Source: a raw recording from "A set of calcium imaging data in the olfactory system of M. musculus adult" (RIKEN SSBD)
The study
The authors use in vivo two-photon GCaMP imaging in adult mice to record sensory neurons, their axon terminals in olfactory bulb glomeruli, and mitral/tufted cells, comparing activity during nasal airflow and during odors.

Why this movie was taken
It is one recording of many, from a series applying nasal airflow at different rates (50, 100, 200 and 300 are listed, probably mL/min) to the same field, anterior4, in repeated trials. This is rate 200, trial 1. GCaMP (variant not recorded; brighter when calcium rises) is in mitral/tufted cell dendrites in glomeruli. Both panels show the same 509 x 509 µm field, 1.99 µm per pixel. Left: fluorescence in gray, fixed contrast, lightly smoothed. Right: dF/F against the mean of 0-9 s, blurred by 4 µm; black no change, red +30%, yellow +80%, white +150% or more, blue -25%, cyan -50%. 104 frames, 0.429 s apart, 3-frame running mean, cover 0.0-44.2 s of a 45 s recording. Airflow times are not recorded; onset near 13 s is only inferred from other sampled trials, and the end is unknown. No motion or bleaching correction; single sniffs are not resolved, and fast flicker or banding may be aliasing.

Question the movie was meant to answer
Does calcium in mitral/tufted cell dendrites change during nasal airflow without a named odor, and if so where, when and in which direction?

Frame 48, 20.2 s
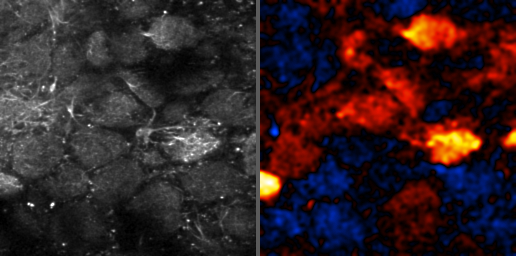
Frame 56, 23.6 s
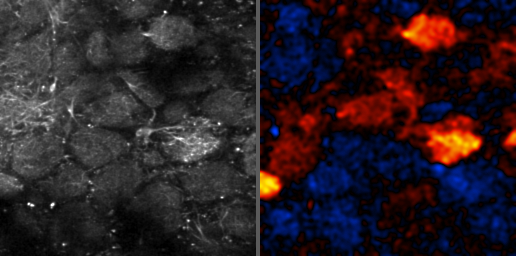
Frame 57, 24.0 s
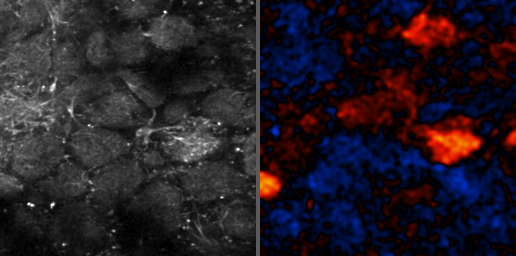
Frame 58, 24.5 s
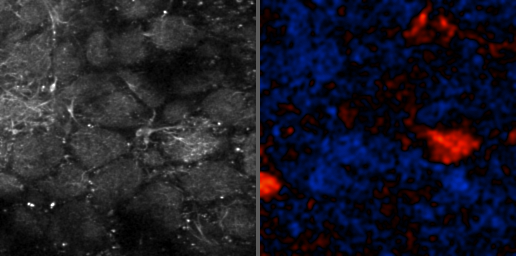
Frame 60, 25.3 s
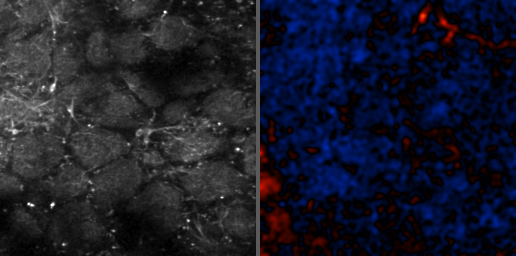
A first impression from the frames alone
Glomeruli that decayed at very different rates collapse together within about 2 s. Seen: between 16 and 23 s the decay differs greatly between glomeruli (some near +10-20%, others +75% or at the display limit). From 23.2 to 25.3 s the remaining ones step down together, including the bright cell's glomerulus from about +60% at 23.6 s to near its mean. This shows indicator unbinding did not set the earlier slow decay. Inference: a maintained common drive, probably airflow, is scaled by glomerulus-specific adaptation or presynaptic gain and then withdrawn. The notes report the same end time in another 200 trial and one at 300, with the sustained part larger at higher flow. A tonic component coding ongoing flow, separate from the onset transient, would be worth establishing.

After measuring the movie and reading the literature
Nasal airflow response steps off at stimulus end
In one field of a mouse olfactory bulb, the glomeruli still active after an initial burst fall together about 10 s after the response began, while one suppressed glomerulus rises at about that time at every airflow rate, which probably marks the air being switched off.

What cannot be tested comes first: no valve or breathing record exists, no sensory-terminal movie of this field was available, and the probable source paper could not be read. Cause and mechanism are therefore inferred.

When air passes through the nose, mitral/tufted dendrites in this field give a burst at about 13.8 s and then settle to very different levels. The first reader saw the surviving glomeruli fall together from 23 to 25 s. The pixels confirm it: 9 of 10 active regions step down, and 341 small blocks reach half-fall at 24.02 s with an interquartile range under one frame. The image does not shift and lower-left glomeruli rise as others fall. The collapse is not complete: the left margin keeps a tail.

It repeats in the other 200 trial (9 of 10) and at 300 (10 of 10), but in only 2 of 10 regions in each 100 trial and 0 of 10 at 50. Excitation there has mostly gone by about 18 s. An event remains, however: one suppressed lower-left glomerulus rebounds in 6 of 6 movies, with a rise larger than any elsewhere in its trace. Its onset ranges from 23.59 to 24.87 s and is latest at 300, so it is not a precise clock. With a common onset, a stimulus of about 10 s ending near 23.4 s is the simplest account.

The statement that indicator unbinding did not set the early decay is supported: the bright glomerulus falls from 172% to 22% in 1.7 s at 100, but from 177% to 97% in 1.7 s at 200. Its onset peak is clipped in 22-39% of pixels, so levels above that are not used.

The plateau grows with flow, for the whole field -3, -3/-4, 12/14 and 34% at 50, 100, 200 and 300. Peaks grow too, about 1.3-fold for the field and up to 1.6-fold in one region. Whether plateau differences reflect adaptation, presynaptic gain or flow thresholds is untested, as is residual odor or pulsed flow.

Flow-dependent mitral activity without odor is known (PMC3027679), and glomerulus-specific adapting and tonic dynamics are known for odor at the glutamate input (PMC8059884). The likely source, Iwata et al. 2017, probably plots these responses. The off-step is ordinary. What may merit follow-up is the flow-tuned plateau and the one glomerulus suppressed at all four rates, seen in one field with one or two trials per rate.

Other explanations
1. Breathing pause or state change. For: breathing unrecorded. Against: an event near 23.6-24.9 s in 6 of 6 trials. About 0.04.

2. Movement, focus, laser or detector step. Against: sub-pixel stability, glomerulus-shaped map, opposite signs. About 0.01.

3. Indicator unbinding as main cause of the early decay. Against: same glomerulus, same starting level, different speed at 100 and 200. About 0.03.

4. Shared fall from overlying fibres or neuropil. Against: survives dark-region subtraction. The dark region itself drops 22-38% after the plateau at 200-300, so some scattered signal exists and the weakest plateaus may be inflated.

5. Residual odor in the air rather than mechanosensation. Cannot be tested here; about 0.25. It does not change the off-step.

6. Pulsed rather than continuous airflow. Plateau fluctuations correlate between trials with median 0.40-0.66 against null medians -0.05 to 0.10, but individual ROIs range from -0.61 to 0.95 and inter-glomerular synchrony is weak. Undecided.

7. Flow threshold or saturation rather than adaptation. Bright hardly grows from 200 to 300 (81/98 to 101%) whereas upper goes from 62/58 to 159%. About even with adaptation.

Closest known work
Nearest for the stimulus: PMC3027679 (opened; Courtiol 2011, rat). Deodorized nasal airflow changed 12 of 45 mitral cells, low flow lowered firing, and it says continuous flow gives continuous firing. Same: flow-dependent M/T activity without odor. Differs: electrophysiology, no glomerular map, no onset/plateau/off separation in the passages read.

Nearest for the dynamics: PMC8059884 (opened; Moran 2021). With odors, glutamate input to M/T dendrites is adapting, sustained or tonic by glomerulus and changes with concentration; many responses return rapidly to baseline; time courses match M/T calcium (r=0.87-0.90). Differs: odor, not airflow.

PMC13116878 (opened): glomerulus-specific basal activity affected by airflow. PMC12506969 (opened): mice discriminate airflow rates by nose. PMC6597857 (opened): some tufted cells excited or suppressed by inhaled clean air; so airflow suppression is known in kind. PMC7378796 (opened): sniff-locking. PMC4585128 (opened): habituation after 30 s of odor. PMC6596515 (Wu 2017, airflow patterns): not openable.

Left as possibly new: flow-tuned plateaus differing between glomeruli, and one glomerulus suppressed at all four rates with an off-rebound. The unread source may already show both.

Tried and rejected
Breakpoint plus exponential fits per glomerulus: many unusable, replaced by half-fall times. Inter-glomerular synchrony of plateau fluctuations: weak (median 0.01-0.37), no shared rhythm claimed. Block half-times at 50 and 100 (8-18 blocks) not used. The rightlow ROI has a drifting baseline; topleft has no step at 200. A second suppressed glomerulus (BL2) was not counted: it is suppressed at 200-300 but above baseline in 100_4. Projection, averaging and excerpting: these are single-plane frames, not projections. The 3-frame running mean blurs steps by about one frame but cannot make a 2-s fall or opposite signs. The 0-9 s baseline division inflates percentages in dark glomeruli (BL1 raw level only 0.02-0.04 of full scale), so BL1 is judged by raw change against its own noise. Fixed contrast clips the onset peak. ROI choice favours active glomeruli; the 8x8 block map does not. No search returned the source paper.

